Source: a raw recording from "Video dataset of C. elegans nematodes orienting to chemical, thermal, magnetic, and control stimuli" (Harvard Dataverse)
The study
The authors film groups of wild-type (N2) day-1 adult C. elegans on agar in chemical, thermal, magnetic and control conditions, to compare the worms' behavioural strategies. The collection has one movie per assay.

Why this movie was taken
It is one repeat of a control for the magnetic assay. The coils carry the same current as for a 0.65 gauss field but antiparallel, so they make no net field, only any heat or electrical disturbance. Nominally 20-30 worms are placed in a droplet at the centre of a 10 cm agar square; they can crawl away only once it is absorbed, at an unrecorded time. Single greyscale USB-microscope view with no fluorescent marker; worms are small bright curves that merge when clumped and may leave or re-enter the view. Only the central ~36 mm is seen (about 56 µm/pixel, inferred). 360 frames, 5 s apart, about 30 min (inferred; no timestamps). Body undulations are not resolved. Blurred-copy subtraction and background dimming also dim worms that stay put for nearly the whole movie and leave dark halos around clumps. Fixed marks are taken to be plate features, reflections or pen marks. Assays were randomly rotated, so image directions have no known meaning.

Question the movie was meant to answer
How do the worms move and distribute over time when the coils carry current but make no net magnetic field?

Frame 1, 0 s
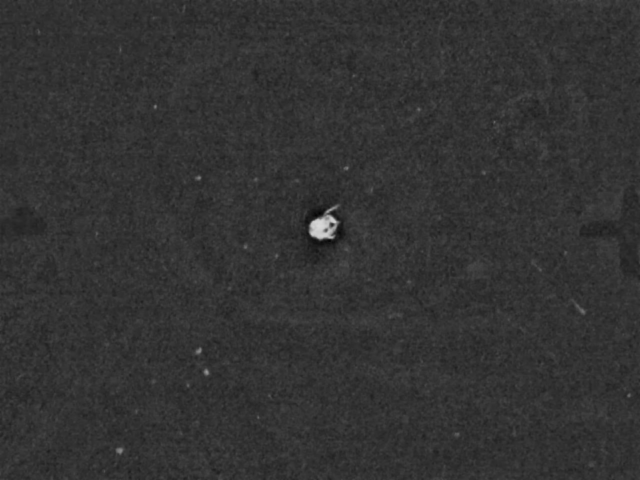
The system is a group of day-1 adult C. elegans, each about 1 mm long, starting together on agar. On a moist surface a worm crawls by passing dorsoventral bends along its body, driven by alternating contraction of body-wall muscles under motor-neuron control; command interneurons switch it between forward runs and reversals or turns. Sensory neurons, many in the head, bias those switches, and without a usable gradient the runs should amount to roughly undirected exploration, wider as time off food lengthens. Because the antiparallel coil currents cancel the field, this assay asks how the worms spread when only heat or electrical disturbance could act on them.

At present the worms are still gathered at the release point. Their bodies overlap in a clump about 1.7 mm across, too dense to count, with small gaps along one side where bodies probably loop apart. The surface tension of the droplet is probably holding them together, although the liquid itself cannot be made out. One slender body, close to a worm's length, projects from the clump, so a worm may be starting to leave or simply lie at the droplet's edge; one frame cannot show which. A faint worm-sized streak far from the clump could be an early leaver or a plate mark. Dispersal has barely begun, if at all.

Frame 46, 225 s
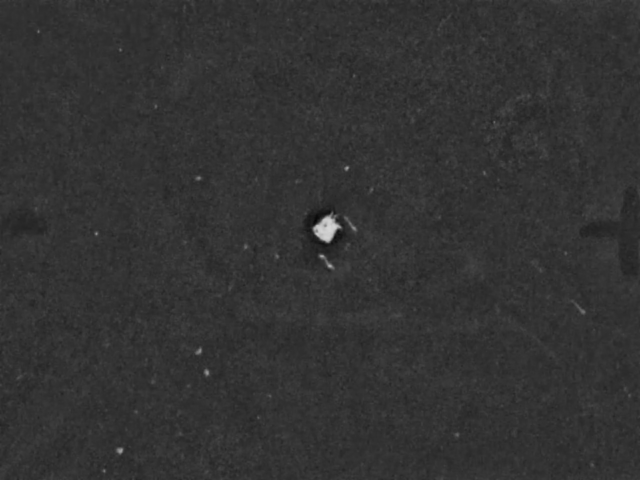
Most worms remain gathered but active, while the first few are getting out onto the agar. The clump keeps changing outline as bodies bend and slide past one another, yet it stays in place and is still about 1.6 mm across, so most animals are probably still held by residual liquid. The body projecting at 0 s was soon drawn back in, so it did not mark a departure.

The first escape comes at 120–130 s, when one worm stretches out of the clump until it pulls free. It runs to about 6 mm by 150 s at roughly 0.25–0.3 mm/s, dwells and reorients 6–7 mm out until about 190 s, then heads back at 0.1–0.25 mm/s, which fits a run ended by reversals or turns and followed by another run. It now lies less than 2 mm from the clump. A second worm, reaching out from about 200 s, has just come free on another side. Two leavers, one of them returning, are too few to judge direction.

The far streak has not moved, so it is probably a plate mark, not an early leaver.

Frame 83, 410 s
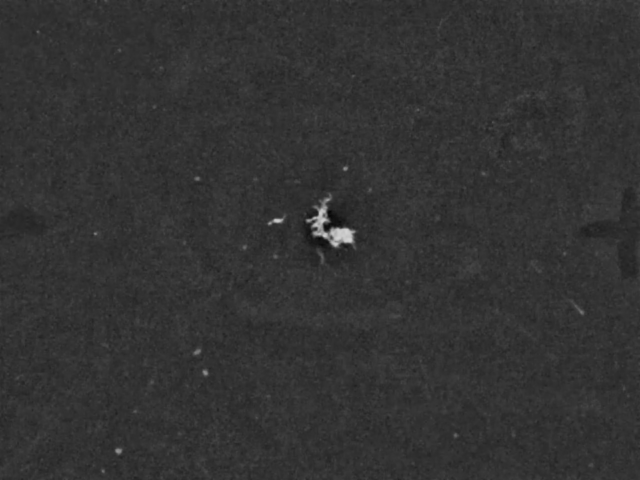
The gathered worms are starting to break apart, probably because the liquid holding them is soaking into the agar. The clump stays compact, with bodies looping out and back, until about 320 s. It then opens into an L by 350 s and by now spreads over about 3 mm, one arm loosening into separate bodies that reach outward, while the other end remains densely packed. This unevenness suggests the liquid film is failing first on one side, though body-wall muscle pushing against weakening surface tension could contribute.

Of the two worms near the clump at 225 s, the earlier leaver rejoins by 235 s, while the newer one makes a long excursion. It runs out to about 9 mm by 270 s, doubles back and forth, swings in to about 4–5 mm around 320 s and out again to about 8 mm at 360 s. Most of this is at 0.1–0.3 mm/s, which fits runs broken by reversals and turns. It then heads straight back from about 390 s and now lies just outside the group. On the opposite side a body stretching out at 400 s has pulled free and is already about 3 mm away. No shared direction is evident.

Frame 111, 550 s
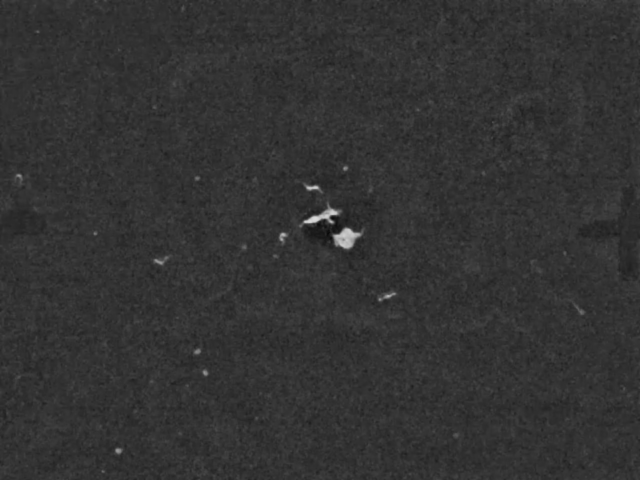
The looser end of the group is now releasing worms in a burst, while the dense end still holds together. The L pinches at its bend and by about 435 s has become two separate clusters. Between 480 and 505 s the looser cluster shrinks as free worms rise from two to about seven, whereas the compact one stays about 1.5 mm across. This supports liquid failing unevenly: probably, once the film thins there, body-wall muscle can overcome capillary pull and bending becomes crawling.

Escape is not final. Only about five free worms are in view now, and the looser cluster has lengthened to about 2.3 mm, so some nearby leavers probably rejoined it.

Speeds vary. The worm that came back from the first long excursion creeps along beside the group at about 0.04 mm/s until 480 s. Another leaves at 500 s and circles around the group at about 0.2 mm/s, staying 3–6 mm out. The farthest, now about 17 mm out, covered the last 8 mm in 25 s at roughly 0.3 mm/s, a long forward run. Free worms lie on several sides, too few to show a directional bias.

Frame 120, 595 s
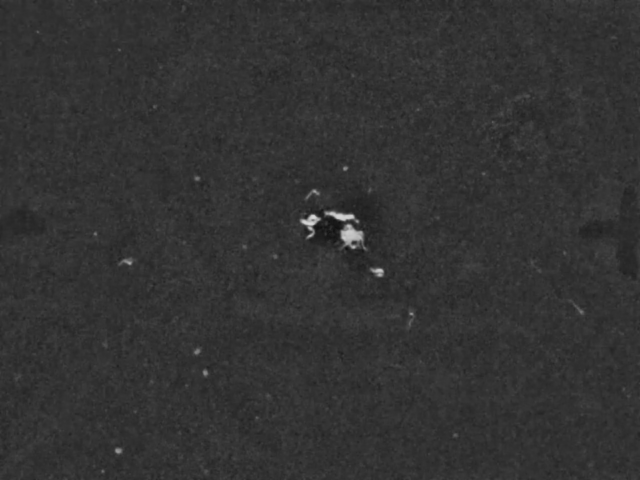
The dense cluster loosens at its edge and lets a worm slip out, so the holding film is probably weakening there too, although most of the cluster stays together. It is a solid mass until about 565 s, then gaps and looping bodies appear, and a body stretches out by 580 s. By 585–590 s one slender, bright piece, probably a single worm, lies about 2.4 mm away, and it is now doubled over. The remaining cluster is about 1.3 mm across with bodies splaying from its edge. Meanwhile the looser cluster divides in two by 580 s.

Return still offsets release: the worm just beyond the looser cluster at 550 s merges back by 560 s. Another lingers 2–3 mm out until 585 s, then skirts the group's edge and now lies just outside it. Of the roamers, one nearly stalls from 560 to 580 s before running at about 0.17 mm/s; another heads back toward the group, then outward again, which fits reversals and turns. The farthest worm probably left the view. The remaining free worms lie on different sides, with no shared heading.

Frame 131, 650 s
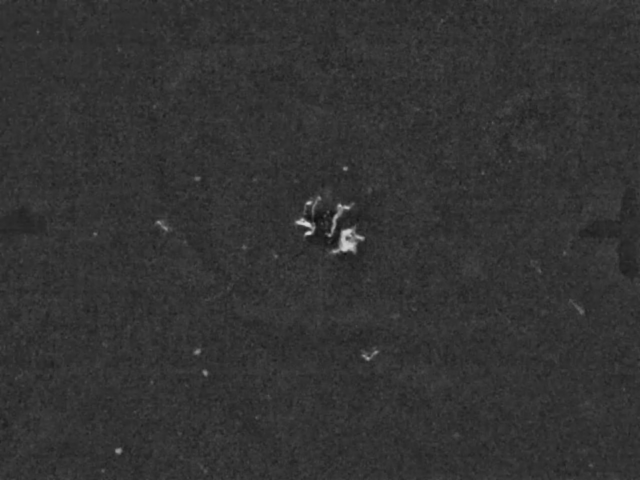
The group loosens and regathers without a clear net loss. The doubled piece near the dense cluster unfolds by 605 s, with a second slender body beside it, but the first is back against the cluster by about 610 s and the second by about 625 s. Residual capillary pull, or worms turning back at the edge of the wet area, could explain this. The dense cluster remains about 1.3 mm across, though a gap now opens within it. Across from it, bodies separate by 630 s and reconnect by 640 s, briefly lining the ground the group has vacated, while the small ring-like cluster stretches into a strand about 2.3 mm long, too long for one worm.

Both distant roamers change heading. One runs outward, pauses around 620 s, doubles back, then leaves on a new course at 0.15–0.2 mm/s, resembling the reversal-and-turn sequence known in C. elegans. The other balls up at 615 s and backtracks, consistent with a sharp turn. They show no shared heading.

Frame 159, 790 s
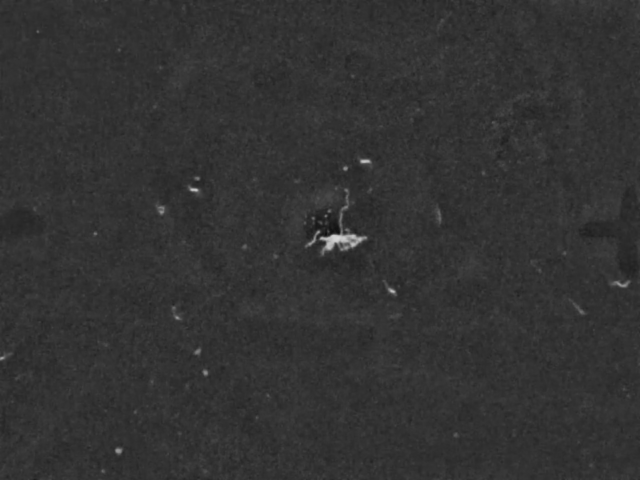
The group is now shedding worms with a clear net gain: free animals rise from about two at 650 s to about eight. The looser clusters have merged into the dense one by about 715 s, though a strand still lies across part of the ground they held until about 770 s. The dense cluster draws out to about 2.7 mm by now, with gaps between bodies, which supports the liquid having failed unevenly. A strand of about 2.5 mm extending from it is probably at least two worms in line. Specks in the vacated area could be eggs or debris.

The leavers differ in behaviour. One that slips out beside the dense cluster at 695 s makes a nearly straight run of about 14 mm at 0.2–0.26 mm/s and reaches the edge of view by 760 s. Another comes off the opposite side by 705 s and is about 9 mm out within 40 s. An older roamer swings toward the group and then curves away at about 0.1–0.2 mm/s. One more leaver lingers about 3–5.5 mm out, bending sharply at 745 s, as expected when turns interrupt runs, while another gets about 4.5 mm out by 675 s and turns back to rejoin. Worms lie on several sides, so no common heading is evident.

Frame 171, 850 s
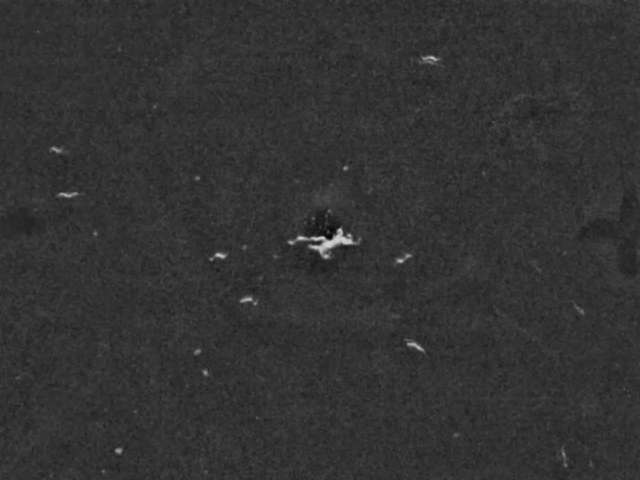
The free worms are exploring individually while the remaining group exchanges members with the surrounding agar. About eight are loose, as at 790 s, but one has left the view and a new leaver has replaced it. The group spreads and tightens repeatedly, from about 2 mm at 840 s to about 4 mm now. The long strand broke up by 800 s, confirming more than one worm, and its pieces rejoined by 820 s. Another worm that peels off at 810 s is back by 830–840 s, so whatever gathers them is still at work, whether leftover liquid, contact between worms or turning.

Steering differs among animals. One sweeps an arc of roughly 180° at 0.2–0.27 mm/s without an obvious stop, suggesting a sustained bias in dorsoventral bending. Another turns back around 830–840 s while its neighbour keeps going outward. A third runs fairly straight at about 0.3 mm/s, whereas others dawdle, two edging back toward the group. Headings remain unaligned. The specks stay put, consistent with eggs or debris.

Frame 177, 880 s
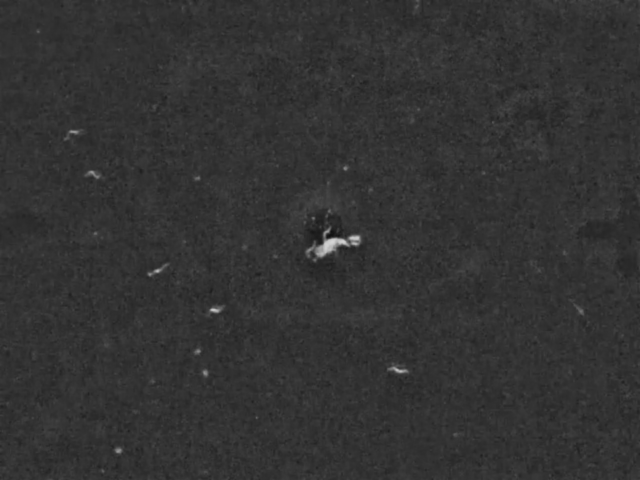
No worm clearly breaks free this time. The free count falls from eight to about five, with a sixth at the view's edge, because one worm about 4 mm from the group's centre crawls back at about 0.2 mm/s and merges by 865 s, while two others reach or cross the edge. The group contracts from about 4 to 3 mm. A body loops and coils over the vacated ground at 865–870 s but stays attached, so bending alone does not guarantee escape; residual liquid or contact may still hold it.

Most roamers redirect. One about 11 mm out heads back in, then reverses around 865 s and leaves at about 0.3 mm/s. Two nearer worms edge groupward, bend sharply around 865 s, then move off at 0.1–0.2 mm/s, resembling reversal-and-turn steering. Another doubles back after 870 s. These three finish moving roughly the same way, but two worms farther out, at 14–16 mm, swing through gradual U-turns onto different headings, so these few brief runs cannot establish a directional bias.

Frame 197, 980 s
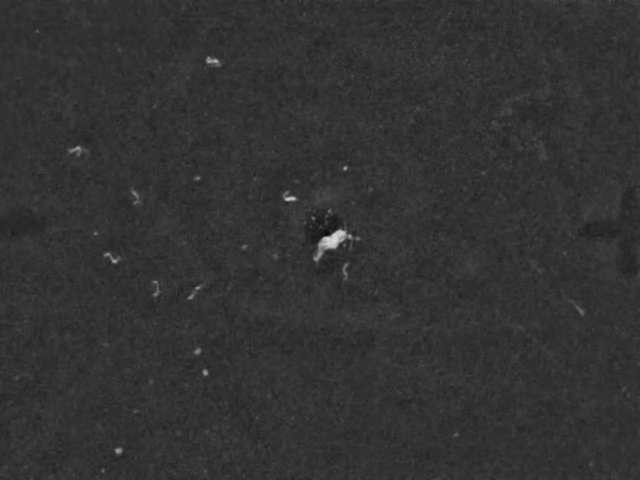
The system now looks like a patchy balance of departure, exploration and return rather than steady spreading. Free worms rise from five to about eight, counting two within about 3.5 mm of the group, which draws in from about 3 to 2.4 mm. One worm pulls out of the group at 890–895 s and makes a long curving run at about 0.29 mm/s to 14 mm out by 950 s, then turns inward and out again. Another, starting about 8 mm out, runs back at about 0.23 mm/s, touches the group at 940 s, and by 945 s a worm is moving off the other side along the same line. It probably brushed past without being held, and is now slow and curled about 3 mm out. Such a pass suggests that touching the group need not trap a worm, so whatever holds the rest, moisture or contact, is weak or patchy.

One of the outermost roamers nearly stalls around 920–940 s, then turns inward at 0.15–0.2 mm/s, while another enters the view and slows. Others creep or pause, consistent with frequent reorientation. All six distant worms lie on the same side of the group, but their headings differ. Chance, shared release history or an unmeasured cue, such as heat, could produce this imbalance; one control repeat cannot separate them.

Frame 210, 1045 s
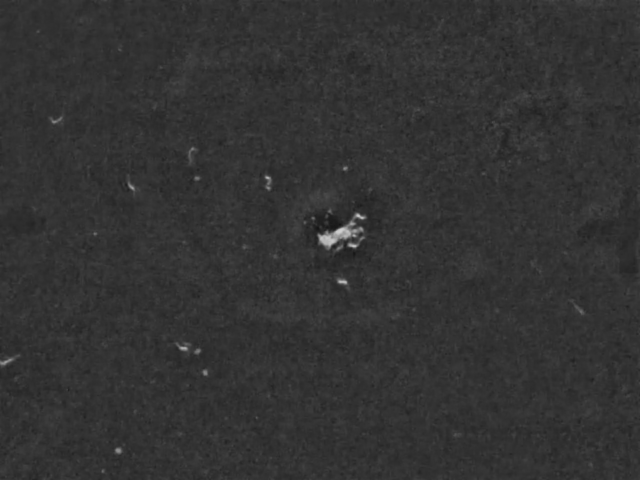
The group stays loosely bound while free worms redistribute: seven are now out, one at the view's edge, after another left by 1035 s. Several bodies reach outward by 1000 s, making the group star-shaped, and it now spans about 3.3 mm with open loops. Yet the slim worm beside it is no longer separate by 1025 s, so it probably rejoined, and the one now about 2.4 mm out probably came off a projecting arm afterwards. Separation remains reversible, which fits leftover moisture or contact holding worms weakly.

The roamers alternate dwelling with running. One about 12 mm out lingers until about 1010 s, then travels at 0.25–0.28 mm/s, consistent with a switch to sustained forward crawling. Another arcs at about 0.2 mm/s, then slows and bends near 1035 s. A third turns groupward, then backtracks from about 1000 s, while one shuttles out to about 6 mm and back. The roamers remain on one side of the group, but without a common heading; shared release history or an unmeasured cue could still explain that.

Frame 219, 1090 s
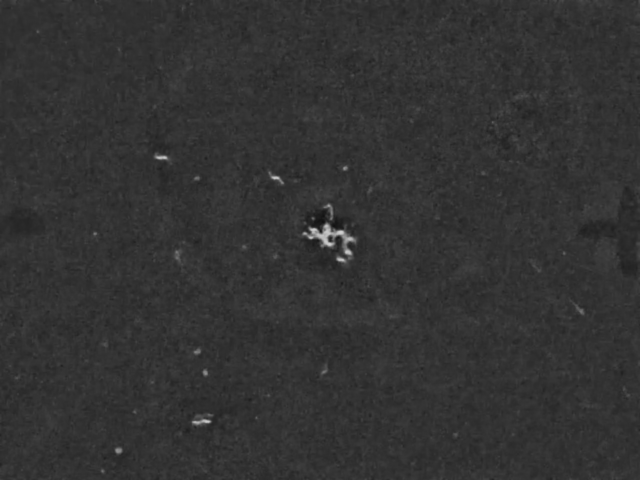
The group again sheds a worm without steadily shrinking: five or six free worms remain in view, against seven at 1045 s, because departures past the edge and a probable return offset new release. The group draws in to about 2 mm by 1060 s, then opens into loops and arms about 3.3 mm across, with bodies reaching over the vacated ground; active bending continues while most stay in contact.

A worm appears beside the group at 1060 s and makes a nearly straight run of about 0.23 mm/s that ends 7 to 8 mm out. Another lingers nearby until 1085 s, then probably rejoins. Elsewhere one roamer reverses course between 1060 and 1070 s and runs inward before slowing, consistent with a reversal or sharp turn, while another curves through a gradual U-turn at about 0.14 mm/s. That worm now shows a fainter parallel copy of itself, probably a reflection, so it is one animal and not a touching pair. A third slows almost to a stop. Such mixed headings still suggest individual exploration rather than a shared cue.

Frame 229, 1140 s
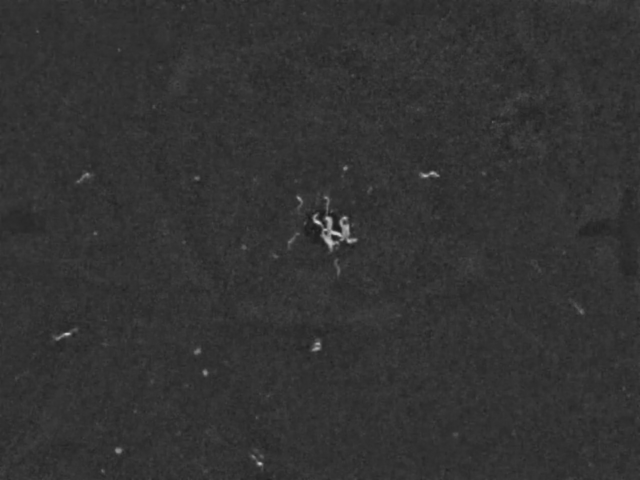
The group sheds worms with a net gain again: about eight animals are separate or nearly so, against five or six at 1090 s, although one left the view after a long run at about 0.25 mm/s. The core stretches into a cross about 3 mm wide, then opens into looped, individually visible bodies over about 2.4 mm. This suggests that whatever holds it is weakening, with fewer animals left inside, though earlier loosening reversed.

A new leaver seen by 1115 s reaches about 6 mm from the group at 0.16 mm/s on the side recently empty of roamers, weakening the case for a shared directional cue. Another gets about 4 mm out by 1130 s, then turns back, while a third edges groupward from its lingering spot. Farther away, one worm dwells until 1105 s before running outward at 0.2 mm/s, another stays within about 1 mm, repeatedly changing posture, and one enters the view at 1120 s and runs inward at about 0.27 mm/s. Such contrasts fit individual run-and-turn control.

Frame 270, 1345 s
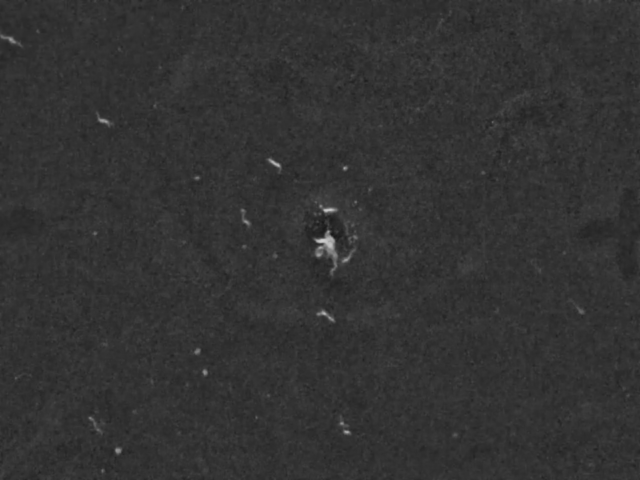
The group is losing members overall, although release and return still alternate. About eight worms are separate at 1140 s, a further burst raises this to about ten by 1175 s, and about nine are separate now; the knot left behind is smaller, so some leavers have probably gone out of view. By 1210 s it narrows to a strip about 2.4 mm long, with bodies apparently side by side and end to end. At 1275 s only about four worms are clearly free and the group has several arms, suggesting some returned. It then sheds again, leaving a core about 1.3 mm across.

N2 worms are known as weak aggregators, at least on food, and liquid films can pull touching worms together in either social or solitary strains (PMC6522220), so thin water films are a likelier hold than active attraction. The vacated ground bears specks that mostly stay put, and a second patch of them is exposed where the dense end had lain. They could be eggs, though debris is possible.

New leavers explore the formerly emptier sides between 1175 and 1240 s, and one then lingers within about 1 mm until 1275 s. The distant worms now lie mostly on the earlier side, without a clear shared heading, so directional bias remains unproven.

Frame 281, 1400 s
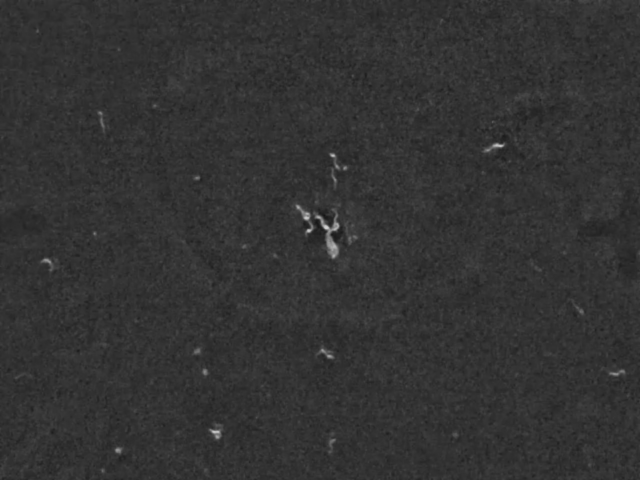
The group is coming apart into linked strands, while departures and arrivals slightly outpace returns: about eleven worms are now separate or nearly so, against nine at 1345 s. Two nearby worms crawl groupward by 1355 s; one probably joins an extending arm by 1365 s, while the other lingers beside it. What remains is a Y about 2.9 mm long with one dense limb, plus a detached, knotted strand, probably two worms. Such narrow contacts fit weak adhesion by thin water films better than a droplet enclosing everyone.

A worm just outside the group at 1355 s probably weaves outward at 0.2–0.35 mm/s, ending 10–11 mm away on the emptier side, where another has entered the view. That weakens the apparent one-sidedness. Elsewhere, one inward runner slows, balls up at 1390 s and backtracks; another dwells near the group, balls up at 1380 s, then moves along its edge and outward. Both resemble reversal-and-turn steering. Headings remain mixed, consistent with individual exploration.

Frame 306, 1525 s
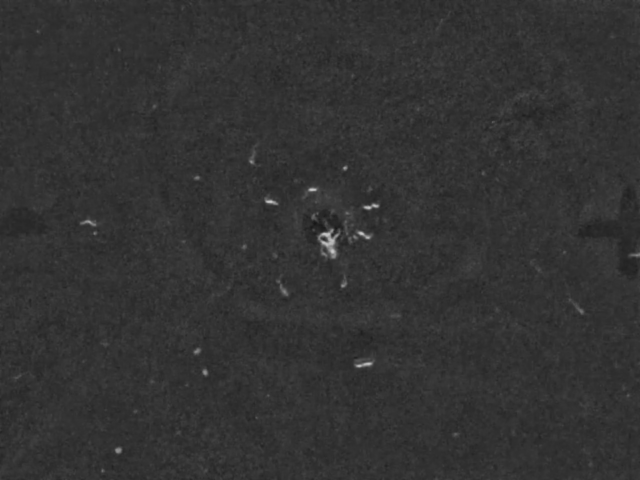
The group keeps fraying into single worms, most of which now search close by. The Y and its knotted strand break into smaller pieces by 1420–1440 s, and a body reaching from the dense end at 1440 s has detached by about 1450 s. The dense limb then opens into loops; the core stretches to about 3 mm at 1505 s before contracting to under 2 mm, so body contact or moisture probably still holds a few worms.

About ten worms are separate, one at the view's edge, after a dip to six or seven around 1485 s as roamers left and some worms probably rejoined. Six lie within about 4 mm, on nearly all sides of the core, which further weakens the earlier one-sidedness and any shared cue.

The leaver that was 10–11 mm out at 1400 s arcs on at about 0.28 mm/s to the view's edge by 1430 s, then hovers there, slipping in and out of view until about 1470 s. Another dwells near the same edge through 1505 s, and a third creeps groupward at about 0.1 mm/s after 1460 s. Many worms staying near resembles the local search known in worms recently taken off food, though recent release alone could explain it.

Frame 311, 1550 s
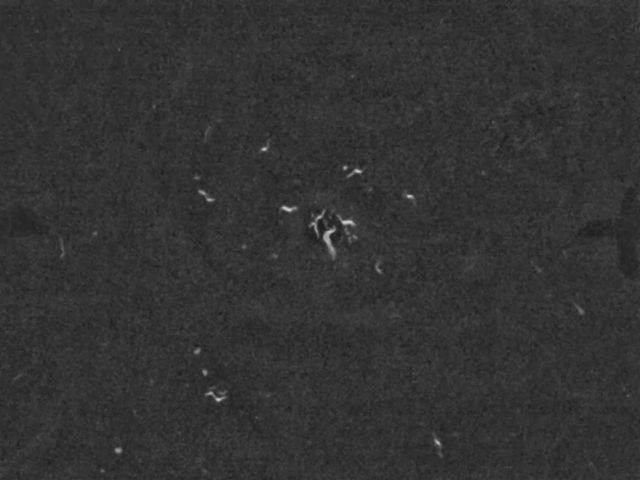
The group has come apart into a few strands while the released worms fan out. By 1550 s the core is one thick limb about 1.5 mm long, probably two or three worms side by side, plus a thin crossed pair. One worm breaks free by 1540 s and pauses about 2.5 mm out; a second reaching out behind it turns back in, and another has just pulled clear on the opposite side. With an edge worm gone, about eleven are separate.

Only about four stay within 4 mm, so recent release explains the crowding at 1525 s better than sustained local search. Two outer worms run at about 0.3 mm/s along curving paths, consistent with sustained forward drive plus a dorsoventral bending bias. A nearer one balls up at 1530 and 1545 s and changes course each time, as in sharp turns, while another shuttles near the view's edge. Headings fan widely, fitting individual exploration without a shared cue.

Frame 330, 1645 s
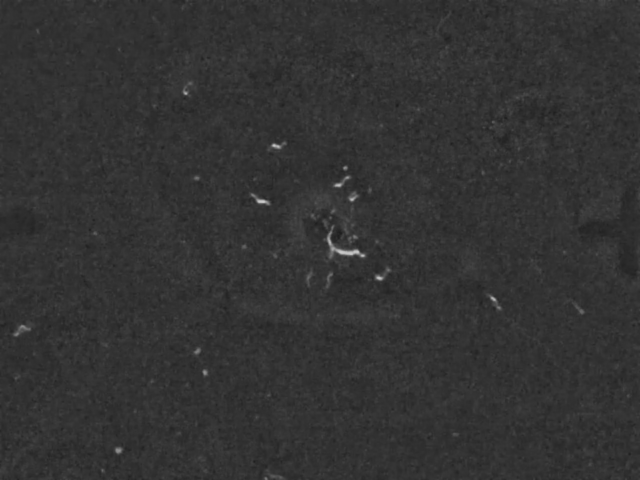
The group has shrunk to a single linked strand as its remaining worms keep swapping places with roamers. The thick limb and thin crossed pair stay linked at 1565 s, then the upper side comes apart by 1580 s and is empty by 1615 s, its stationary specks still fitting eggs or debris. The core narrows to about 1.5 mm, then loops and lengthens into a 3 mm L, too long for one worm. Two bodies beside it at 1630 s probably joined, so contact or thin moisture may still hold a few animals.

About ten or eleven worms are separate, including one at the edge. Up to three worms lie almost end to end nearby at 1615 s but have spread out by 1630 s, arguing against strong contact attraction on drier agar. One probably then runs at 0.22–0.25 mm/s to nearly 10 mm out on the emptier side; another leaves on the opposite side at similar speed. Headings still show no common cue.

